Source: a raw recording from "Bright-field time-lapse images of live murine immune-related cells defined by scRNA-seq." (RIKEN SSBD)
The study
Single live mouse cells were filmed, then isolated by an automated cell picker and profiled by single-cell RNA sequencing, which gave each cell its type. One set covers three cell lines (T cell, leukemia, hematopoietic progenitor), the other primary blood mononuclear cells. No treatment or control is recorded; medium, temperature and substrate are unknown.

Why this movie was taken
It is one of many recordings linking a cell's bright-field appearance to its sequenced type, and was not chosen for any event. The target cell was typed as leukemia line; the lines were apparently imaged as a mixture (inferred from the file name). Any other cell in view is of unknown type. Greyscale transmitted light, Nikon Ti2-E, 20x, one focal plane; brightness is optical contrast and depends on focus, with no fluorescent marker. 30 frames, 1 min apart, 0 to 29 min. The single panel is a 32 x 32 µm crop, enlarged 4x (0.08 µm per pixel as shown), with fixed contrast and no printed clock. The crop appears re-centred each frame, so travel across the dish cannot be read.

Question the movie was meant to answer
No movie-specific question is stated; what do the outline, internal texture and any contacts of this cell look like over 29 min, and do they change?

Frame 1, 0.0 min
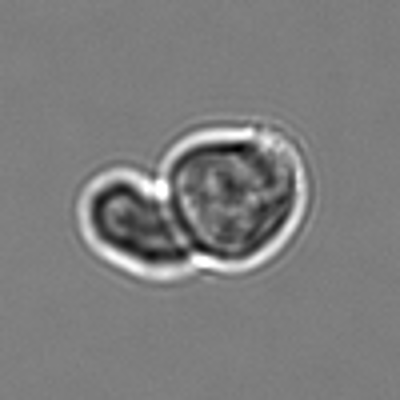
A round, suspension-type blood cell is joined to a smaller, elongated body along a broad, nearly straight junction, with a notch at each end and a line visible between them. They could be adhering neighbours, daughters of a recent division, or one cell with a large rounded lobe such as a uropod, the bulbous rear of a polarised white blood cell. I call them the larger cell and the smaller body. The line does not decide this: in other recordings of this line, a knob continuous with its cell is at times crossed by a similar line at its neck. The sizes, about 10 µm across against roughly 5 by 8 µm, give the smaller body perhaps a fifth of the volume, which argues against a symmetric division.

The target was typed as leukemia line by sequencing, but the crop centres on the pair, so if these are two cells the frame alone does not say which was sequenced; the larger is my guess.

In cells like these, a large nucleus fills most of the volume, and a contractile actin cortex under the membrane sets the outline. Local cortical weakening or actin assembly can push out blebs or ruffles, and leukemic lymphocytes can polarise with a leading edge opposite a uropod (PMC7010256). Contrast here comes from refraction, so it reports thickness and focus, not molecules.

The larger cell has mottled contents, probably nucleus and organelles, set to one side of a clearer, granular-edged region facing away from the smaller body. That region could be a protrusion or ruffle, making this cell polarised. Both outlines are intact, with no sign of lysis. The next 29 minutes test whether the junction, the outline and this region persist.

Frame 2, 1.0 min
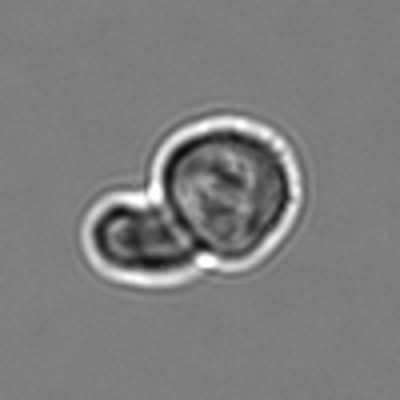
The larger cell has reshaped its free side within a minute. The granular, uneven edge facing away from the smaller body is now a nearly smooth, rounded contour with only a few small beads, while a clearer crescent still separates it from the mottled contents. The crescent supports a cell still polarised at this moment, with the nucleus and organelles probably held back from cytoplasm on that side. Fine ruffles or small blebs there have probably been drawn in as the cortex reassembled and contracted; in other cells, a bleb expands for 10-30 s and is retracted over 1-2 min (PMC4632591). A small tilt or focus change could contribute, since the internal mottling has also rearranged.

The smaller body keeps its broad junction and the line across it stays visible, but it has become slimmer and its free end has swung by roughly 10-15° around the junction. Cortical contraction could do this, as could passive pivoting or rolling of the pair. The attachment has held through the change, which does not distinguish neighbours, daughters or a lobe of the same cell.

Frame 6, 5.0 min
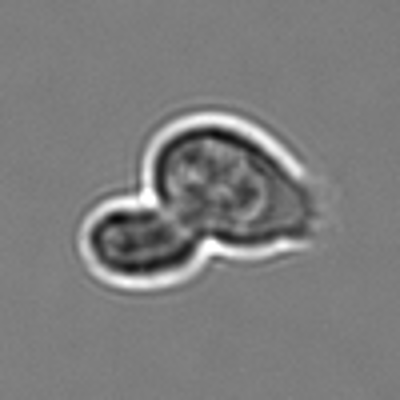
The larger cell has broken its round symmetry and is pushing out a broad protrusion directed away from the smaller body. It first rounds up, with the mottled contents nearly filling it at 2-3 min and the earlier crescent reduced to a thin arc, so the asymmetry is being rebuilt. By 4 min its rim opens locally on the far side, and by 5 min the body tapers toward a broad edge with faint, ragged fringes. The loss of the refractive rim there suggests a thin sheet rather than rupture, since the contents stay in place. Its ragged shape fits actin-driven ruffling or a lamellipodium better than a smooth, round bleb, though a bleb could have started it.

The rounded mottled body, probably the nucleus, stays behind about 3-4 µm of clearer cytoplasm.

The smaller body changes little and stays attached. The dark line at its base is as strong as the free rim at 2-3 min, weaker at 4 min, and interrupted at 5 min, when mottled contents of the larger cell reach the junction. Tilt or thinning of the larger cell could hide a boundary between two cells, or the line could be an optical edge over a neck that was continuous all along. Fusion is not needed to explain it.

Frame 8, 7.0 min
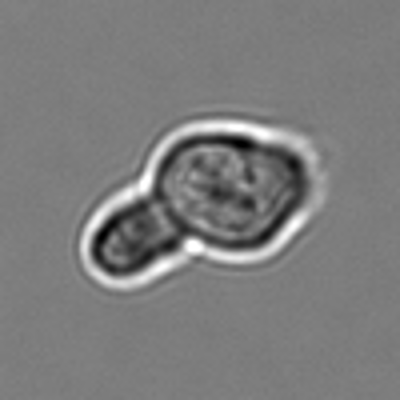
The larger cell replaces its thin, ragged sheet with a thicker, rounded end while keeping its protrusion on the side away from the smaller body. By 6 min the refractive rim has largely closed around the far side, leaving only a faint fringe at one corner, and by 7 min that side is blunt, with a weak fringe persisting outside it. Quick resealing of the outline argues further against rupture. Thin actin-rich ruffles probably folded back or were drawn in as cortical contraction and cytoplasm filled the end, although part of the sheet may simply have lifted out of focus.

Clearer cytoplasm narrows to a curved band at 6 min, then lies mostly toward one corner at 7 min, so the protruding end and the nucleus behind it are probably shifting within a polarised cell.

At 6 min the larger cell is bent over a deep notch, its mottled contents reach the base of the smaller body, and the dark line between them is only about half as strong as the free rim. By 7 min the line is clearer again, the notch is shallower, and the smaller body swings more into line with the larger cell and tapers slightly. A line that fades and returns within minutes is at least partly optical, so it cannot tell two touching cells from one cell with a constricted lobe. The junction stays about 6 µm wide.

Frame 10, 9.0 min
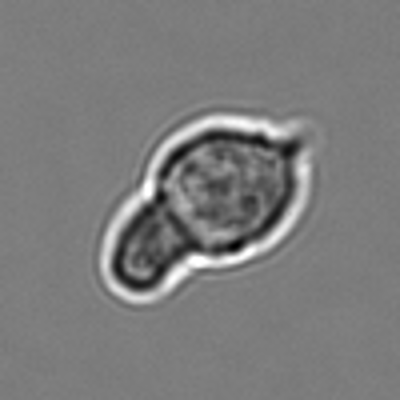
The larger cell rounds up and confines its far-side protrusion to a narrow point. By 8 min the blunt region has mostly been drawn in, leaving a faint fringe over a small part of the rim. By 9 min a dark-based spur about 2 µm long with a blurred tip remains, and mottled contents nearly fill the body. Cortical contraction has probably pushed cytoplasm back while a small actin-rich remnant persists. The spur could also be newly extended, or a tether to the substrate.

With travel unreadable, this pole could be a leading or a trailing one. A rounded lobe opposite a ruffling edge would fit a rear uropod and a leading front, but only if the smaller body belongs to the same cell.

Between 8 and 9 min the spur and the smaller body turn the same way, the spur by roughly 20° and the smaller body by about 10-15°, so much of the change could be rotation of the whole pair, with the spur staying nearly opposite the junction. This is consistent with mechanical coupling and an axis held over this minute, although drag or pivoting on the substrate could drive the turn. The line across the junction stays visible and the junction broad, so there is no sign of separation.

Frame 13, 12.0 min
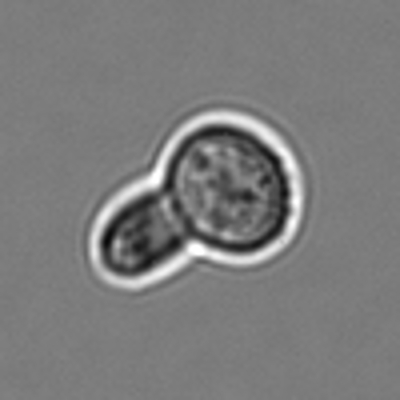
The larger cell withdraws its far-side protrusion and rounds up, so its protrusive activity is episodic. At 10 min the spur is gone, and the rim opens faintly about a quarter-turn or less around from it, while the smaller body barely shifts. By 11 min that opening has closed into a smooth, rounded outline. Cortical actomyosin tension probably dominates once actin assembly at the edge subsides, much as at 2-3 min. Small beads on the far rim at 12 min may be new microprotrusions, but are too slight to call a restart.

The active site moved without the pair turning with it, so activity recurs broadly on the side away from the smaller body rather than at one fixed point.

The smaller body pivots by about 10° between 11 and 12 min while the junction hardly turns, becoming straighter-sided, with mottled contents toward its free end and a clearer zone near the larger cell. It could be reshaping itself or rolling. A pale line between two dark edges marks the junction. That would suit two cortices pressed together, but a folded or narrowed neck within one cell could look the same. The attachment persists.

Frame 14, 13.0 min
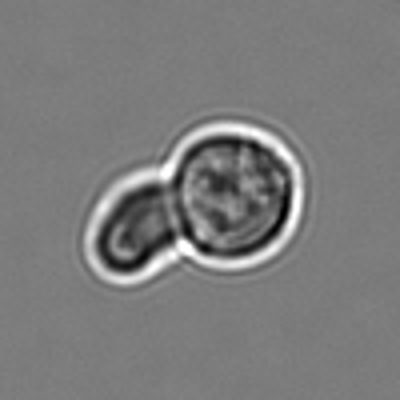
The smaller body bends within a minute, changing from a nearly straight-sided shape to a bean. One flank bulges while the opposite flank becomes concave beside the notch. The junction tilts by about 14° and the free end swings the same way by roughly 10° around the larger cell, so rotation of the whole pair accounts for much of the movement, but a rigid turn in the image plane would not curve the flanks. Uneven cortical contraction in the smaller body could bend it, or the larger cell could be turning the attached end against drag on the free end; rolling of an already curved body is also possible. Its mottling is also softer, which rotation or a focus shift could explain.

The larger cell stays rounded and looks slightly smaller in outline, consistent with continued cortical tension, although focus could account for so small a difference. The beads on its far rim have not grown; a slight angular corner remains there, so protrusion has not clearly restarted.

The pale line persists and the junction is about as wide as before: the attachment withstands the bending, with no sign of separation.

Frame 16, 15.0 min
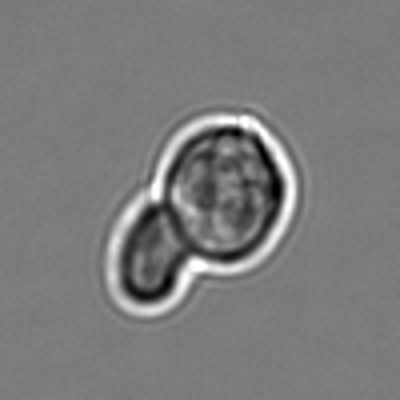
The larger cell restarts protrusion and withdraws it again within two minutes, so its activity is still episodic. At 14 min it pushes a broad lobe, about 6 µm wide with a 3 µm depth of clearer, sparsely granular cytoplasm, out of the side away from the smaller body. Shoulders at the lobe's base and a weaker refractive rim suggest a thinner pseudopod or a bleb filling with cytoplasm. Its granules argue against a freshly inflated bleb. Behind it, a pale arc outlines the rounded, mottled body, supporting the nucleus interpretation.

By 15 min this cell is compact again, with a flattened far face between two blunt corners. Cortical actomyosin contraction has probably drawn the lobe in, although some could be hidden by the pair turning.

By 15 min the junction turns by about 11° and the smaller body by 20° or more in the same direction, so the pair partly rotates together and the smaller body also pivots. It becomes less bent, making its bean shape transient. The line at its base is weak at 14 min, while the lobe is out, and strong again at 15 min. The attachment continues, but the flicker of the line leaves open whether two cells or one are involved.

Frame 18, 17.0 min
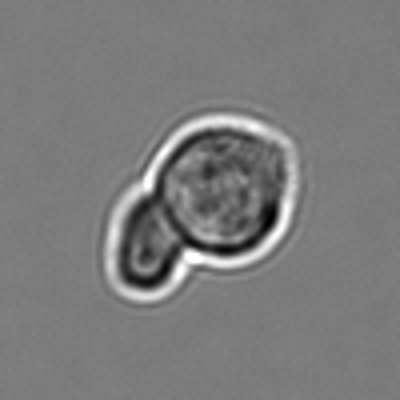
The larger cell finishes drawing in its far side, then pushes it out again within a minute. By 16 min the flattened face and its two corners have gone, leaving a nearly circular outline, as expected when cortical tension dominates. By 17 min a blunt, angular point rises about 1 µm beyond that circle, almost directly opposite the junction and where the face had been flat. The dark inner edge is much weaker around it, suggesting thinner cytoplasm. Fine granules fill the point behind the rounded, probably nuclear body. An angular, granular tip fits actin-driven protrusion somewhat better than a fresh, smooth bleb. Its return to the side away from the smaller body gives modest support to a polarity bias, without showing which way the cell would crawl.

The cell's flank also flattens toward one notch, making that notch shallower, perhaps because the body is stretched between junction and protrusion. The smaller body keeps its tapered shape and the line at its base stays visible, so the attachment outlasts this cycle too.

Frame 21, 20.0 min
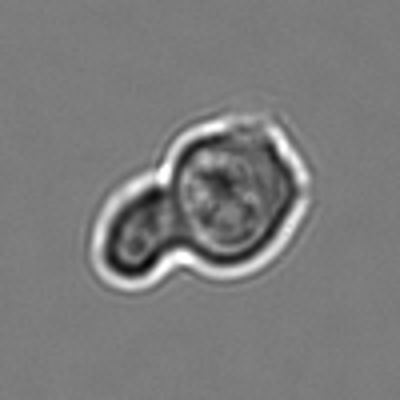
The larger cell runs another protrusion cycle, with the active site moving along its free side. By 18 min the point has lengthened into a tapered tip about 2 µm beyond the rounded body and shifted sideways by roughly 30° from its 17 min position, while the smaller body barely moves, so whole-pair rotation cannot explain the shift. By 19 min cortical contraction has probably drawn it in, leaving fine beads on the far rim. By 20 min the far side is angular again: two corners flank a flatter face, and the refractive rim is frayed at one of them, probably a thin actin-rich ruffle. Clearer cytoplasm about 2 µm deep separates this face from the rounded mottled body, further supporting a nucleus held back from the active edge.

By 19 min the smaller body and its junction turn together by about 10°, as a turn of the whole pair would produce. The smaller body does not lengthen measurably, but one flank becomes concave near the notch; rolling or pulling could do this. The line at its base is fainter at 19-20 min, most on the concave side, where the grey interiors nearly merge. The junction width is unchanged, so the attachment continues, with the number of cells still open.

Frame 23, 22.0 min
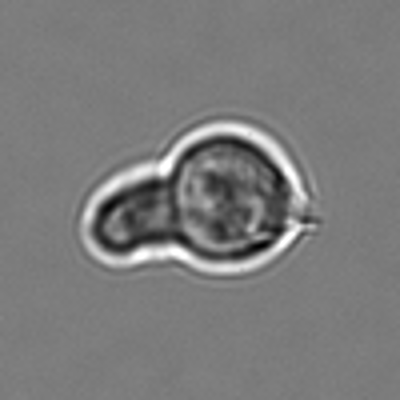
The larger cell completes one more withdrawal and then starts a new, much narrower protrusion. By 21 min both corners and the frayed ruffle have gone. The outline is smooth and nearly circular, and mottled contents nearly fill it, as expected when cortical contraction draws cytoplasm back. By 22 min the far side tapers to a point bearing a thin, dark-and-pale spur about 2 µm long, almost opposite the junction. A curved pale line and a streak run inside its base, probably the edge of the nucleus or a membrane fold. The spur recalls the one at 9 min, and it could be an actin-rich microspike or a fibre tethered to the substrate.

The smaller body barely moves until 21 min, then swings by roughly 15°, with the junction turning by a similar amount, and lengthens slightly, while one notch grows shallower. Tension along the junction-to-spur axis could align the pair, though passive turning of the whole pair could too. The dark line at the base is distinct at 21 min and weaker again at 22 min. It fades in several frames with protrusions, perhaps because the larger cell thins or tilts near the junction then. The attachment continues.

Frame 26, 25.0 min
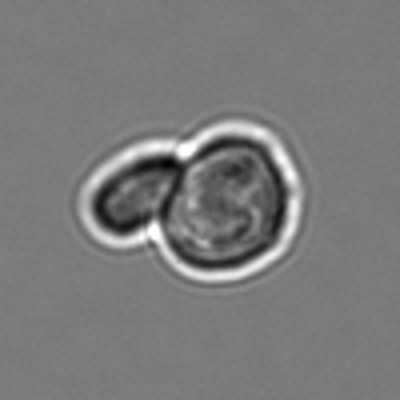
The larger cell opens and withdraws a broad sheet within two minutes. By 23 min the spur has gone and the body is round, with only short streaks inside its former base, possibly folded membrane. By 24 min a ragged, thin sheet about 7 µm wide and 3 µm deep opens on the side away from the smaller body, while the mottled, probably nuclear body stays behind. Its frayed edge and weak refractive rim fit actin-driven ruffling, much as at 5 min. By 25 min the sheet is withdrawn and the refractive rim is closed around a compact, slightly angular outline, probably through cortical contraction.

The smaller body is longer and bent while the sheet is out, then looks shorter and straighter as the junction and the body turn together by about 20°. The line at its base is weak at 24 min, where the interiors nearly merge, and becomes a sharp dark line at 25 min when the larger cell rounds up. Released tension across the pair could contribute, but turning of the pair in focus is enough to explain it. A line that sharpens as the cell rounds fits either touching cells or a neck that is pinched or overlapped. The junction stays nearly as wide, so the attachment holds.

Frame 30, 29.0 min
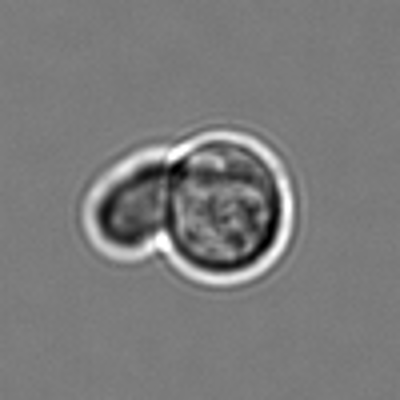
The larger cell runs one more protrusion cycle, then ends rounded with its interior rearranged. At 26 min it tapers to a dark, blunt spur about 2 µm long, roughly opposite the smaller body. By 27 min the spur is gone, leaving a flattened, slightly frayed face beyond a pale arc that probably marks the nuclear edge. By 28 min cortical contraction has probably closed the outline into a smooth curve. A straight pale streak about 5 µm long crosses the interior, perhaps a membrane fold or nuclear furrow.

At 29 min a clearer zone with a thin inner rim lies along one flank, reaching the notch, and the mottled body sits opposite. Cytoplasm may be collecting at a new site, or the cell may have rolled. It is not yet a protrusion, so it does not show that the active side has changed.

The smaller body keeps its size, but at 28 min one notch almost disappears, so its outline runs nearly smoothly onto the larger cell's flank before the notch returns at 29 min. The line at its base remains visible. The attachment thus outlasts repeated protrusion cycles over 29 min, without separation or lysis. Whether it joins two cells or a uropod-like lobe to its own cell stays unresolved; the persistence and the steady position opposite the protrusions fit a lobe well.

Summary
A blood cell about 10 µm across keeps a smaller body attached at a broad junction for 29 min while it repeatedly protrudes and rounds up. Local actin assembly probably pushes out its free side and cortical actomyosin tension draws it back, though neither is labelled. A ragged sheet opens at 5 min, becomes a blunt lobe by 7 min and a spur at 9 min, and the cell is round at 11-13 min. A granular lobe at 14 min, a point at 17-18 min, a frayed angular face at 20 min, spurs at 22 and 26 min and a sheet at 24 min follow, most withdrawn within one to three minutes. Mottled contents, probably mainly nucleus, stay behind clearer cytoplasm during larger protrusions. The smaller body pivots and bends, notably at 13 min, but forms no comparable protrusion. It may be a second cell or a uropod-like lobe of the same cell. At 29 min the larger cell is round, with clearer cytoplasm along one flank. I see no division, lysis or separation.

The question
The movie answers partly. The larger cell's outline clearly changes, between nearly circular (13, 21, 29 min) and lobed, angular or ragged (5, 7, 14, 20, 24 min). Its mottling also changes, and clearer cytoplasm appears beside protrusions or, at 29 min, along one flank; rotation and focus contribute, so individual organelles cannot be followed. The junction turns but persists in every frame, about 6-7 µm between its notches. The line across it is strong at 2-3, 16, 26 and 29 min and faint or interrupted at 5-6, 14, 19 and 24 min, so it does not prove a membrane boundary. If there are two cells, the movie does not show which was sequenced; if the smaller body is a lobe, the ambiguity disappears. Three other recordings of this line also protrude repeatedly, and two of them carry a rounded knob that is continuous with its cell yet sometimes looks cut off by a line. One progenitor recording stays nearly round. So few cells cannot define what is typical.

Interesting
1. The larger cell's clear protrusions open within about 60° of the point opposite the smaller body, although most of its rim is exposed. The hidden edge at the junction cannot explain this. A retained front-rear axis, or suppression of protrusion near a contact, could. I am confident of the bias, less of the cause. Imaging actin and myosin in cells with and without the smaller body, with Arp2/3 or myosin inhibition, would test this.

2. The smaller body stays attached despite pivoting and bending. A uropod-like lobe now seems at least as likely as a second cell: it has roughly a fifth of the larger cell's volume, lies opposite the protrusions, and resembles knobs in other cells of this line. In migrating T cells the uropod lies behind the nucleus, opposite the lamellipodium (PMC2808253). A steady, often sharp line at its base still allows an unequal daughter or another cell type. Membrane and DNA dyes, uropod markers, photobleaching across the junction and lineage filming would distinguish these.

3. The line at the junction often weakens when the larger cell protrudes (5-6, 14, 24 min) and sharpens when it rounds up (2-3, 16, 25 min). The cell may thin and spread near the junction, then pinch or overlap it as the cortex contracts. Confidence is low because tilt and focus could mimic this and the link is not seen at every protrusion (17-18, 26 min). Three-dimensional imaging every few seconds with a membrane dye would test it.

